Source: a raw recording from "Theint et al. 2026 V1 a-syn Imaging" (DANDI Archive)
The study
Lewy body dementias involve alpha-synuclein aggregates in cortical neurons and impaired visual perception. Thy1-jRGECO1a mice were injected in primary visual cortex (V1) with alpha-synuclein pre-formed fibrils, which seed aggregates, or a control solution, then imaged awake through a cranial window over the following months.

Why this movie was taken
It is one of many recordings collected to measure spontaneous and visually evoked activity; nobody chose it for its content, so it may be uneventful. Mouse 122 (session label: male), awake and head-fixed, 7 months after injection; fibril or control is not stated. Two-photon, upper-layer V1, 92 µm deep. Left: jRGECO1a fluorescence (shown in grey), brighter when neurons and their processes fire; it does not report aggregates. Right: same field, dF/F above each pixel's 30th percentile, black 0% to white +60%; faint flickering grain is photon noise. Pixels 1.1 µm. By protocol, gratings in one of 8 directions were shown to the opposite eye for 1 s, with 3 s of gray between; onsets and directions are not in the file. Excerpt 0-59.6 s, 150 frames, each averaging 4 raw frames (10 Hz; 0.4 s per frame), rigidly aligned and smoothed; depth motion remains and fast events are blurred.

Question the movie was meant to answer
What activity, if any, appears in this field during grating presentation, and where and when?

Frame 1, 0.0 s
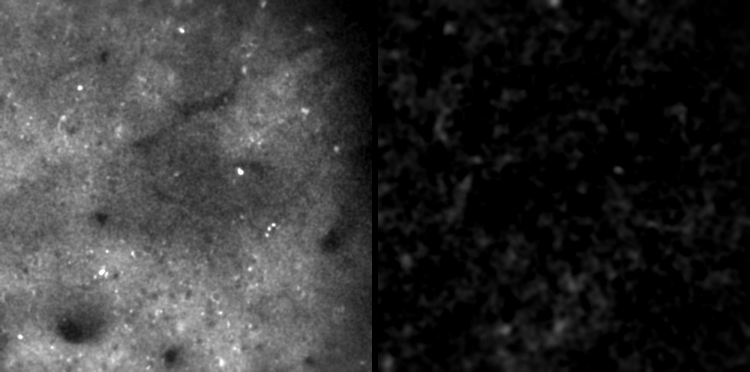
This field is the top of visual cortex, where a dense felt of neuropil fills the space between blood vessels. At 92 µm, near the border of layers 1 and 2, much of the labelled material is probably apical dendrites of layer 2/3 and layer 5 pyramidal cells, mixed with their axons, because Thy1 drives jRGECO1a mainly in excitatory neurons. Vessels exclude the indicator, so they show as a dark branching line and dark round profiles. Few cell bodies stand out. The compact, very bright spots could be indicator accumulated in lysosomes, which is known for jRGECO1a, or autofluorescent lipofuscin in this aged tissue; they cannot be read as alpha-synuclein aggregates.

When these neurons spike or receive strong input, calcium enters and jRGECO1a brightens. Gratings normally recruit cells tuned to their direction, while locomotion and arousal can raise activity more broadly. The recording therefore tests whether processes here respond repeatedly, locally or together, months after injection.

At the start the network is near its resting level: dF/F is close to zero almost everywhere, with only weak patches, slightly denser in the lower neuropil, and a faint elongated streak that might be a process. None is clearly above noise or residual motion yet.

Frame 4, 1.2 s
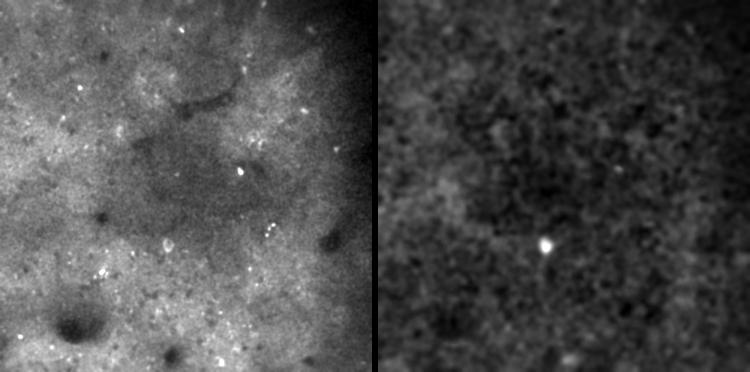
One neuron has probably just fired a burst. Between 0.8 and 1.2 s a soma-sized ring just below the central dim region, barely distinguishable before, lights up, and its dF/F goes from a faint patch to nearly 60%. The ring fits calcium-bound jRGECO1a in cytoplasm around a dim nucleus, so this is probably a superficial layer 2 pyramidal cell, previously hidden because a quiet soma is no brighter than the surrounding felt. A faint tail below it may be its proximal dendrite. A rise within one or two 0.4 s frames suits several closely spaced spikes.

The neuropil also rises, first as a weak patch to one side at 0.4 s and then across most of the field by 1.2 s, when the tissue is about 12% brighter than at the start. The fixed bright spots and the contrast of the branching vessel hold steady, so shared synaptic and axonal input, from a grating or arousal, is likelier than depth motion or extra light. The streak seen at the start has not persisted.

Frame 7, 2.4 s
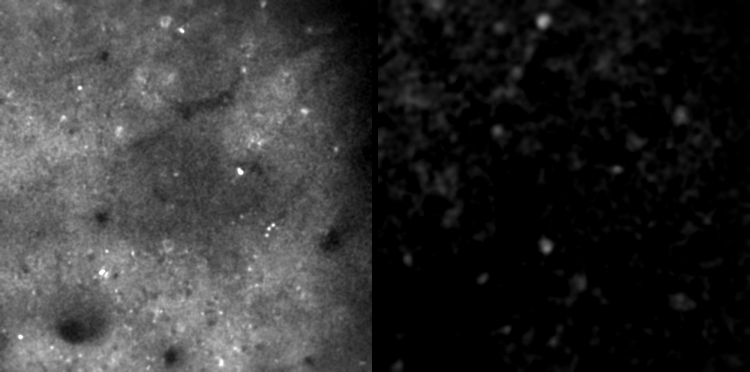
The shared activity is subsiding while individual neurons follow their own time courses. Neuropil dF/F stays raised through 1.6 s, then falls, first in the central and lower neuropil by 2.0 s and last toward the upper left, until little remains at 2.4 s. Common input has probably ended, and pumps and exchangers are clearing calcium from dendrites and axons.

The first active soma keeps nearly its full contrast to 2.0 s and is clearly dimmer at 2.4 s. In anaesthetized Thy1-jRGECO1a mice the signal halves in only 0.11-0.18 s after a visual response (PMC6181368), so such a plateau probably means the cell kept spiking for most of a second rather than clearing calcium slowly. A second soma-sized ring appears near the upper edge only at 2.4 s, when the neuropil is nearly quiet, so this cell probably fired later than the broad rise.

The contrast of the branching vessel stays the same, so a depth shift is not needed to explain either change. Without stimulus times, neither cell can be called grating-driven.

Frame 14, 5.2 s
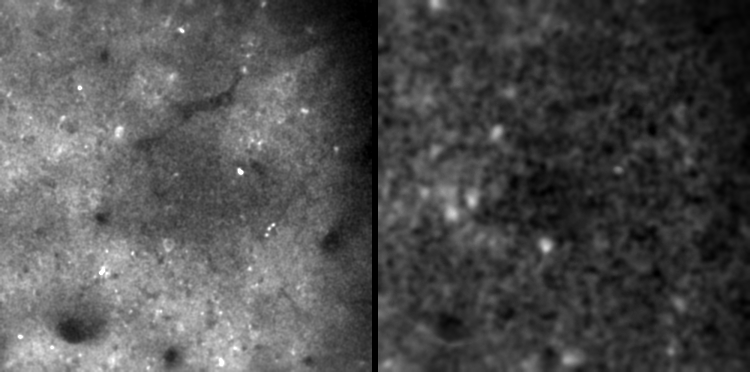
A second round of shared activity is building, this time from one neuropil area. From 2.8 to 4.0 s neuropil dF/F stays low, while a cell near the lower edge is active on its own, from 3.2 s and fading by 4.4 s. At 4.4 s a weak patch rises in the neuropil on the left, strengthens at 4.8 s, and by 5.2 s holds two compact spots, probably small somata or dendrites, while dF/F rises across most of the field. The large vessel profile at lower left stays dark, as expected if labelled processes are brightening.

Single cells join separately. A compact profile at the left end of the branching vessel brightens abruptly at 4.4 s, then dims but stays visible. The soma below the central dim region that fired near 1.2 s begins to rise at 4.8 s and is bright again at 5.2 s. The two rises are 4 s apart, matching the grating cycle, but one repeat cannot exclude arousal or chance.

The upper-edge ring of 2.4 s had already vanished by 2.8 s. That is fast, but jRGECO1a in Thy1 lines can halve within 0.2 s (PMC6181368), so brief firing remains a fair explanation.

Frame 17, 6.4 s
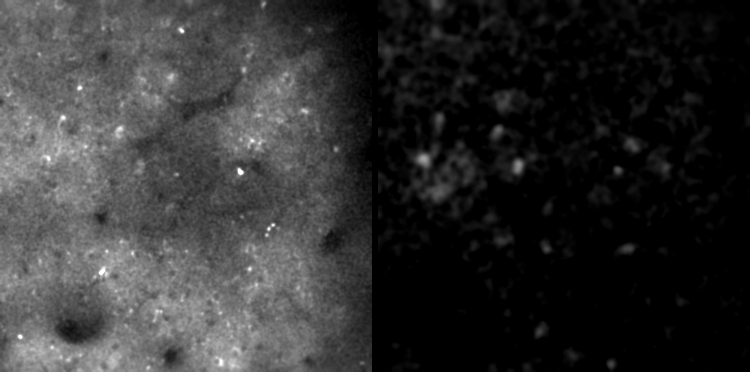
The local activity on the left outlasts the field-wide rise. That patch of neuropil strengthens to 5.6 s, when it stands about 10% above the rest of the field and more compact profiles join the first two, and it is still raised at 6.4 s. Two seconds of local elevation, through changes elsewhere, best fits sustained input to neighbouring dendrites and axons.

By 6.0 s the early pair and the soma below the central dim region have nearly gone, while a new set lights up nearer the branching vessel, including small rings on the left that look like somata with dim nuclei. One group of cells probably hands over to another. Neuropil dF/F falls first in the lower field, then most of the field goes dark within 0.4 s. The branching vessel keeps its contrast and the fine texture of the tissue does not change measurably, so a shared loss of neuropil drive explains this better than a new optical plane, and jRGECO1a in Thy1 mice is fast enough to follow it (PMC6181368).

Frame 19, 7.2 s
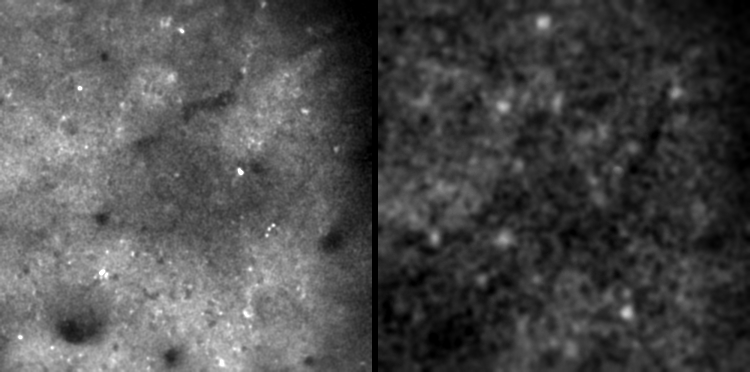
The shared signal swings from its lowest point so far to high again within one frame, and a different set of neurons takes over. At 6.8 s the tissue is dimmer by about a tenth and dF/F is near zero almost everywhere, leaving a few compact profiles, including two that had stayed bright on the left and near the branching vessel. The fixed bright spots keep their brightness through such losses, so light loss is unlikely, and a drop in calcium across the neuropil is the better reading, perhaps as common input pauses.

By 7.2 s those two profiles have largely gone and most of the neuropil has risen, again most strongly on the left and above. The upper-edge cell seen at 2.4 s lights up again, and so does a ring-shaped soma in the lower field with a thin process rising from it, probably a dendrite. The vessels keep their form relative to the tissue, so these cells are more probably firing than moving into view. This shared rise comes only about 2 s after the last, so it does not fit a simple 4 s grating rhythm; arousal or other spontaneous input could cause it.

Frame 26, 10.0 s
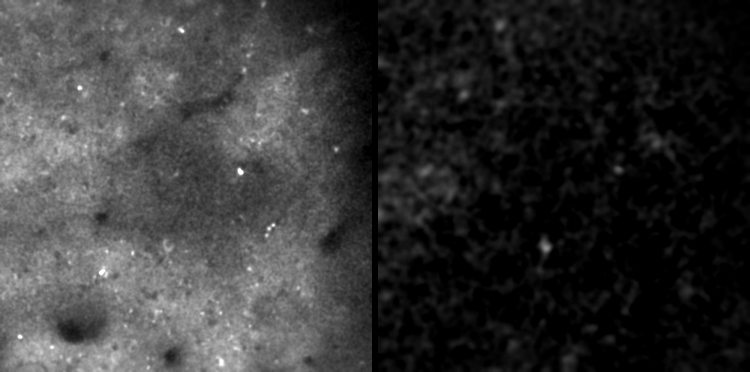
The shared signal dies away while two cells fire through it, and then one returns almost alone. Neuropil dF/F peaks at 7.6 s, is falling by 8.0 s and is low at 8.4 s. The upper-edge ring, its neighbouring bright spot steady, also peaks at 7.6 s and has mostly faded by 8.4 s. The ring-shaped soma in the lower field is instead strongest at 8.4 s, when the neuropil is quiet, so its spiking is not just a copy of the shared signal.

At 9.2 s the soma below the central dim region, active at 1.2 and 5.2 s, lights up a third time, with a thin process that is probably its proximal dendrite. It stays bright at 9.6 s and dims at 10.0 s. Three onsets at 4 s intervals make stimulus-locked firing a serious possibility. Surrounding neuropil is only slightly raised at onset, so calcium probably enters both soma and dendrite because this cell spikes. A weaker neighbour joins at 9.2 s and has faded by 10.0 s. Neuropil rises a little at 9.6 s, then drops within 0.4 s.

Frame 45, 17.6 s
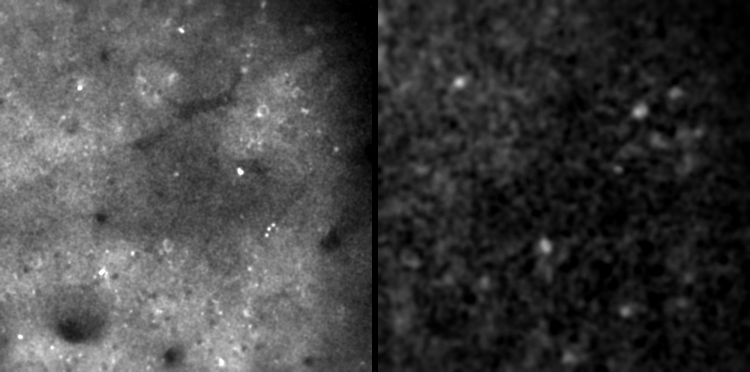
One neuron is now a repeating responder. The small soma below the central dim region is quiet from 10.8 to 12.8 s, bright at 13.2 and 13.6 s, quiet again from 14.4 to 16.8 s, and bright at 17.2 and 17.6 s. Its onsets have come at 4 s intervals since 1.2 s, matching the grating cycle. Directions change between trials, so a response each time would suggest broad tuning or a response to grating onset.

Neuropil follows a looser course. It falls 10-13% below its usual brightness at 10.4-10.8 s, evenly across the field, while the fixed bright spots hold steady; this is probably a real, shared fall in calcium just after the soma's episode. It is slightly raised at 13.2 s, again with the soma, raised once out of turn at 15.2 s, and raised from 17.2 s. Because the soma is silent at 15.2 s, shared input alone does not explain it.

Other cells have their own timing. A ring-shaped soma beyond the branching vessel appears at 15.2 and 17.6 s but not between, another above the vessel at 15.6 s, and an upper-left soma at 17.6 s. The lower-field soma brightens at 11.2 s and again from 16.4 s.

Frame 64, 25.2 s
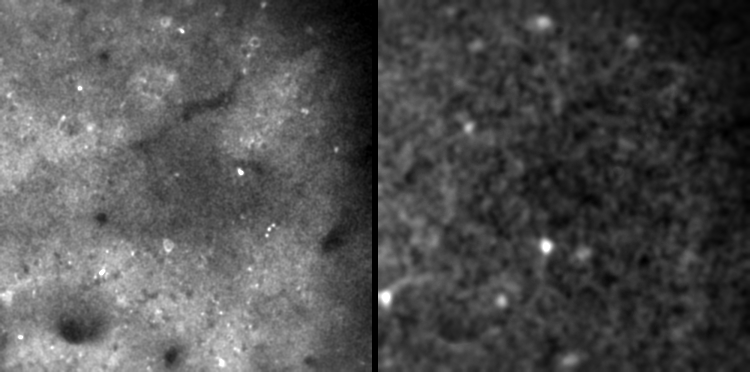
The network now looks as though it is being driven every 4 s. The small soma below the central dim region is quiet from 18.8 to 20.4 s, bright from 21.2 to 22.0 s, quiet again to 24.4 s, then among its strongest at 25.2 s. Neuropil is low at 20.8 and 23.6-24.0 s and raised at 21.6 and 25.2 s, so the field tends to brighten with the soma. Stimulus-locked arousal could contribute, but the vessels keep their form, so depth motion is not needed.

Different partners join this cell. The upper-left soma brightens at 21.6 s, 4 s after its previous response and one frame later than the small soma. A soma at the left edge lights up from 21.2 to 22.4 s and again at 25.2 s, the second time with a curved process over the large vessel, probably a dendrite filling with calcium. The ring beyond the branching vessel, active at 17.6 s, stays silent in both rises, as direction tuning could explain. Other cells fire off the rhythm: the lower-field soma peaks at 18.8 s, with raised neuropil in the upper left, and a soma above the branching vessel flares at 20.4 s in quiet neuropil.

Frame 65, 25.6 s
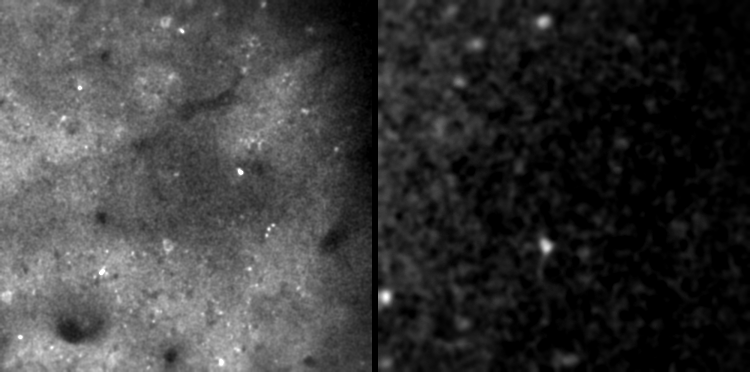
The small soma below the central dim region probably still spikes, or still holds calcium from its latest burst, while most of the surrounding signal falls away. Its dF/F falls only slightly by 25.6 s, and the thin process below it stays visible against much darker neuropil, strengthening the reading of a soma with a proximal dendrite. The left-edge soma also persists at nearly full strength.

The curved process beside that soma vanishes within 0.4 s, along with a lower-neuropil cell, while neuropil drops almost everywhere except the upper left. Thin dendrites have a large surface for their volume and can clear calcium faster than somata, and jRGECO1a in Thy1 lines halves in 0.11-0.18 s (PMC6181368), so one frame is long enough for this loss. The vessels and fine texture do not change measurably, so a depth shift is not required. The upper-edge cell brightens further and two compact neighbours strengthen, so some neurons fire later than the shared rise.

The broad rise at 25.2 s was therefore brief, as expected if input ended while a few somata continued firing.

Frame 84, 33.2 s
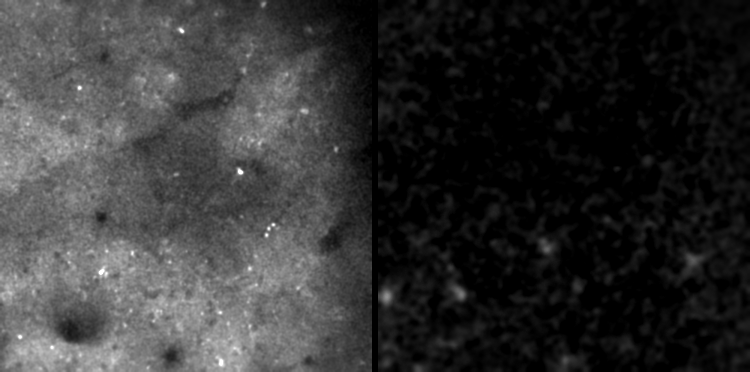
The small soma below the central dim region keeps its 4 s timing, but its latest response is weak. Raised slightly from 27.6 s, it is bright at 29.2-29.6 s, near baseline from 30.8 to 32.4 s, and reaches only about a third of its usual rise at 33.2 s. Repeated grating responses would imply broad direction tuning; the weak one could be a less-preferred direction or a change of state.

Other cells join selectively. A ring-shaped soma beyond the branching vessel flares at 27.2 s. A second in the left neuropil lights up with two neighbours from 27.6 to 28.8 s, one of the largest responses so far, out of phase with the small soma, and is gone by 29.6 s. The left-edge soma returns at 33.2 s but not clearly at 29.2 s.

Neuropil falls sharply at 26.0 s, rises through 28.0-29.6 s, then falls to 13% below its usual level at 30.4-30.8 s. Both falls follow an episode of the small soma by about 1 s. Because fixed bright spots do not dim with the tissue, they probably reflect withdrawn input or inhibition rather than depth motion or lost light. Neuropil stays low at 33.2 s, so the shared rise also fails on the weak trial.

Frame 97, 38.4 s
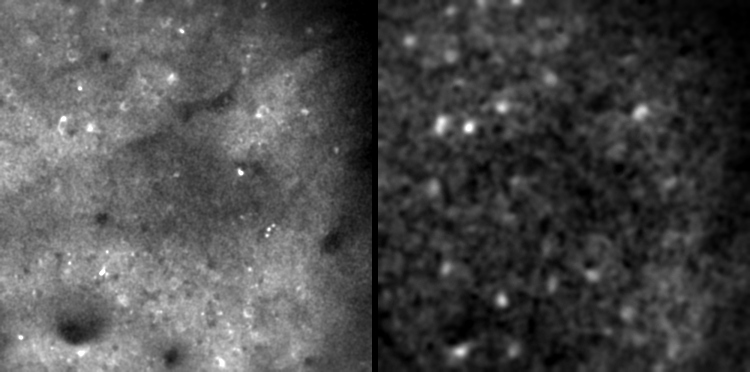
The small soma below the central dim region keeps its rhythm, then a different population of cells fires together. This soma is near baseline from 34.8 to 36.4 s and bright at 37.2 s, 4.0 s after its weak response. The upper-left soma gives its strongest response at 37.2-38.0 s, and the left-edge soma follows at 37.6 s. Three cells returning within two frames strengthen the case for stimulus-locked firing, though onset times are still unknown.

By 38.4 s these have dimmed, and at least half a dozen other soma-sized profiles light up, strongest in the left neuropil and beyond the branching vessel, several with dim nuclei. The branching vessel keeps its contrast and the fine texture of the tissue does not change measurably, so these cells probably fired together. The burst comes about 1.2 s after the small soma's onset, so it could be a response to the grating's end, or arousal.

Before this, a soma well beyond the branching vessel fires alone near 34.8 s. Neuropil rises at 36.0 s, falls at 36.8 s and climbs from 37.2 to 38.4 s, so it mixes a 4 s component with other input.

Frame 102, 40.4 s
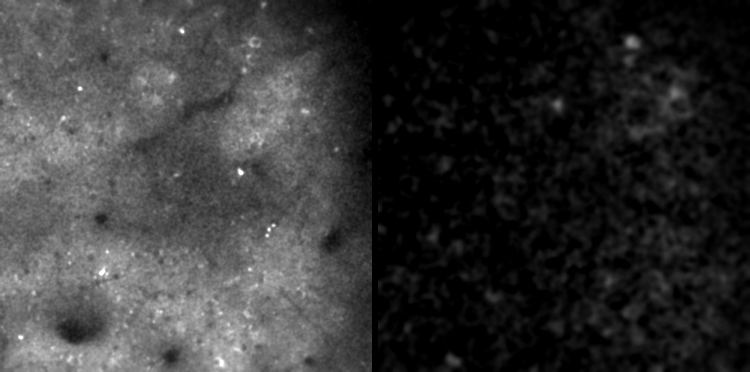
The network passes from the transient group of cells to single neurons. The left neuropil group fades by 38.8 s and is nearly gone at 39.2 s, as a short population burst should. A soma below the small rhythmic one outlasts it slightly, peaking at 38.8 s. By 39.2 s a soma on the upper-left side of the branching vessel and a ring on its other side have appeared, with a forked process near the large vessel that is probably a dendrite.

A ring-shaped soma near the upper end of the branching vessel then gives a clear sign of firing. It is not the upper-edge cell seen earlier, which lies well to its left and is quiet now. Its ring is faintly outlined at 39.2 and 39.6 s, brightens sharply at 40.0 s while neuropil is falling, and is dimmer but visible at 40.4 s. Calcium entering its cytoplasm during a short burst explains this better than the cell moving into view, since the vessel beside it changes little.

Neuropil rises broadly at 39.6 s, then by 40.4 s is almost dark on the left and weakly raised beyond the vessel. This brief rise is off the 4 s rhythm and probably reflects other shared input.

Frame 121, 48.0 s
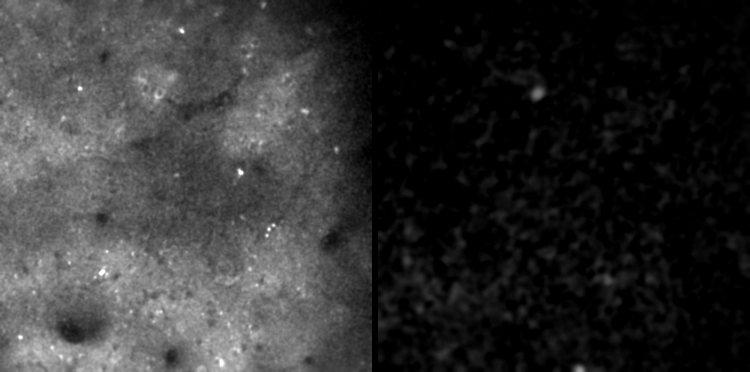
The small soma below the central dim region fires again on schedule, giving the strongest case yet for locking to the stimulus. It is bright from 41.2 to 42.0 s and again at 45.2-45.6 s, and otherwise near baseline, so its onsets remain 4 s apart. Its first episode comes with little neuropil rise; the second comes with raised neuropil, the left-edge soma and several compact profiles on the lower left. Strong shared input is therefore not needed for its response.

After both episodes the neuropil falls deeply: 16% below its usual brightness at 42.4-42.8 s and 17% below at 46.8 s, with another dip at 44.4 s. The fall is nearly even across the field and the vessels stay sharp. Less light or more blood would dim everything, but the fixed bright spots keep their brightness, so calcium in dendrites and axons has probably dropped. Ongoing input may be suppressed or withdrawn after the grating, which fits the timing of two of the three dips.

At 47.6-48.0 s a ring-shaped soma just above the branching vessel is bright in quiet neuropil, so it probably fires outside the main response.

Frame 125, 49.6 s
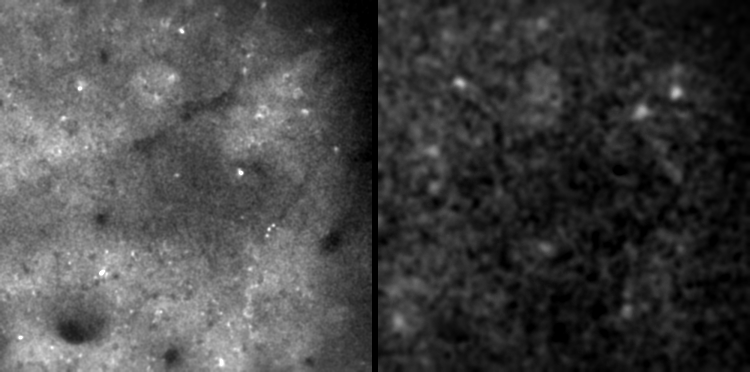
A scattered set of neurons is becoming active as the shared signal returns. The ring-shaped soma above the branching vessel stays bright to 48.4 s and is lost at 48.8 s, when dF/F falls to nearly zero everywhere except a few profiles, including a soma between the two large lower vessels first lit at 48.4 s. Neuropil recovers by 49.2 s, as quick changes in shared input would produce; the fixed bright spots do not follow such swings, so lost light is unlikely.

Activity then builds in steps. At 49.2 s a weak soma-sized profile appears above the large vessel, near but distinct from the left-edge soma, with a curved process close by, and one cell well beyond the branching vessel lights up. By 49.6 s a neighbour joins it, with a thin streak that may be its dendrite, and the upper-left soma responds, one frame behind the expected 4 s time as before. The small soma below the central dim region answers on time at 49.2 s but only weakly, to about a third of its usual rise. Common input could recruit these cells together, while the weak response could reflect a less-preferred direction or a change of state.

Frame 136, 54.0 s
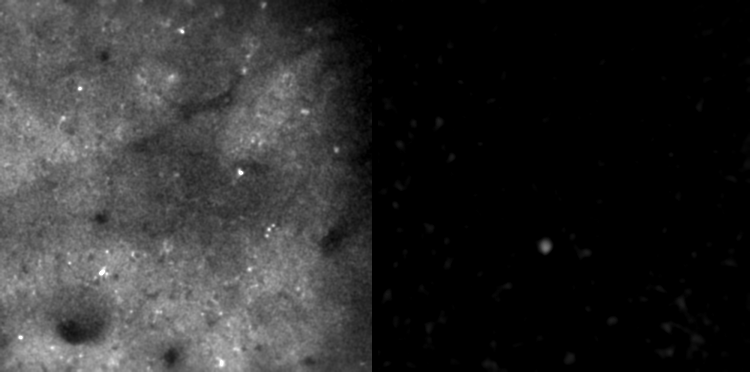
The small soma below the central dim region fires once more, extending its 4 s rhythm from 1.2 s to 53.2 s without a missed cycle. It fades by 50.4 s, is near baseline to 52.4 s, starts to rise at 52.8 s, and is bright by 53.2 s with a faint spot just below it, probably part of its dendrite. Recurrence across so many trials suggests broad direction tuning or a response to grating onset itself. The upper-left soma follows it at 53.6 s, as it usually has.

Other cells take brief, scattered turns between these episodes. The 49.6 s group has largely faded by 50.4 s; a soma near the branching vessel's left end then lights up, followed by a separate cell below the rhythmic soma, strongest at 51.2 s and out of phase with it. The ring near the upper end of the branching vessel fires at 52.8 s.

Neuropil stays low, rises at 52.8-53.2 s, then drops below baseline everywhere at 54.0 s with the vessel still sharp. This fits the falls that followed earlier episodes, and probably marks suppressed or withdrawn input rather than lost light. The soma stays well above its surroundings through that fall, so its own spiking or calcium outlasts the shared drive.

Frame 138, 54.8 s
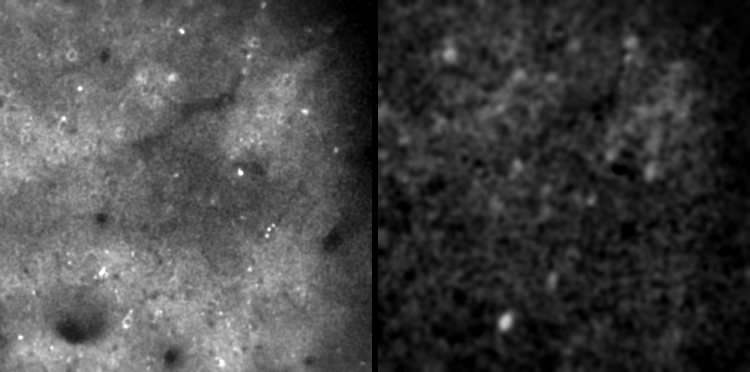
The rhythmic small soma finishes its episode, and a different set of neurons takes over. The soma has nearly gone by 54.4 s and is not evident at 54.8 s even though the surrounding neuropil has recovered, so its calcium has probably cleared.

A compact lower-field cell appears at 54.4 s while most of the neuropil is still at zero, then is gone at 54.8 s. It rises far above the noise, and jRGECO1a in Thy1 lines can halve within 0.2 s (PMC6181368), so a single-frame burst is possible, though one frame is thin evidence. At 54.8 s the strongest response comes from a ring-shaped soma between the two large lower vessels, the same cell that lit up at 48.4 s, now with a short process that is probably its proximal dendrite. Rings at the upper left and near the upper end of the branching vessel light up more weakly.

Neuropil recovers mainly within 0.4 s, out of step with the 4 s rhythm. Shared input has probably resumed. The lower soma rises well above its neighbours, so it is firing in its own right.

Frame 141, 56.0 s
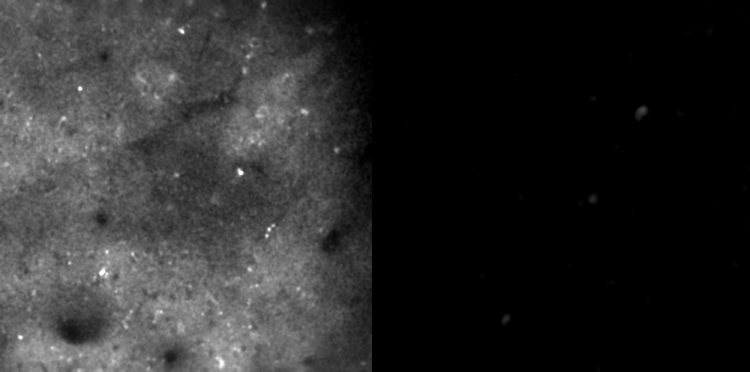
The ring-shaped soma between the two large lower vessels is probably firing for over a second. It stays at nearly full contrast to its surroundings through 55.6 s and is clearly weaker at 56.0 s. In Thy1-jRGECO1a mice the signal halves within 0.2 s once a response ends (PMC6181368), so this plateau suggests continued spiking rather than slow clearance. The upper-left ring is largely gone after 55.2 s, a briefer recruitment.

A different neuron takes its turn beyond the branching vessel: a compact soma lights up at 55.6 s and remains the strongest profile at 56.0 s, although almost everything else falls to zero. A weaker profile inside the central dim region also survives, so both probably hold raised calcium, though two frames are little to judge firing from.

Neuropil drops at 55.2 s, partly recovers, then falls within 0.4 s to 13% below its usual level. As in earlier dips, the branching vessel stays visible and the fixed bright spots do not dim with the tissue, so shared calcium has probably fallen. This dip comes just before the small soma's next expected episode rather than after one, so not every fall can be an after-effect of a grating.

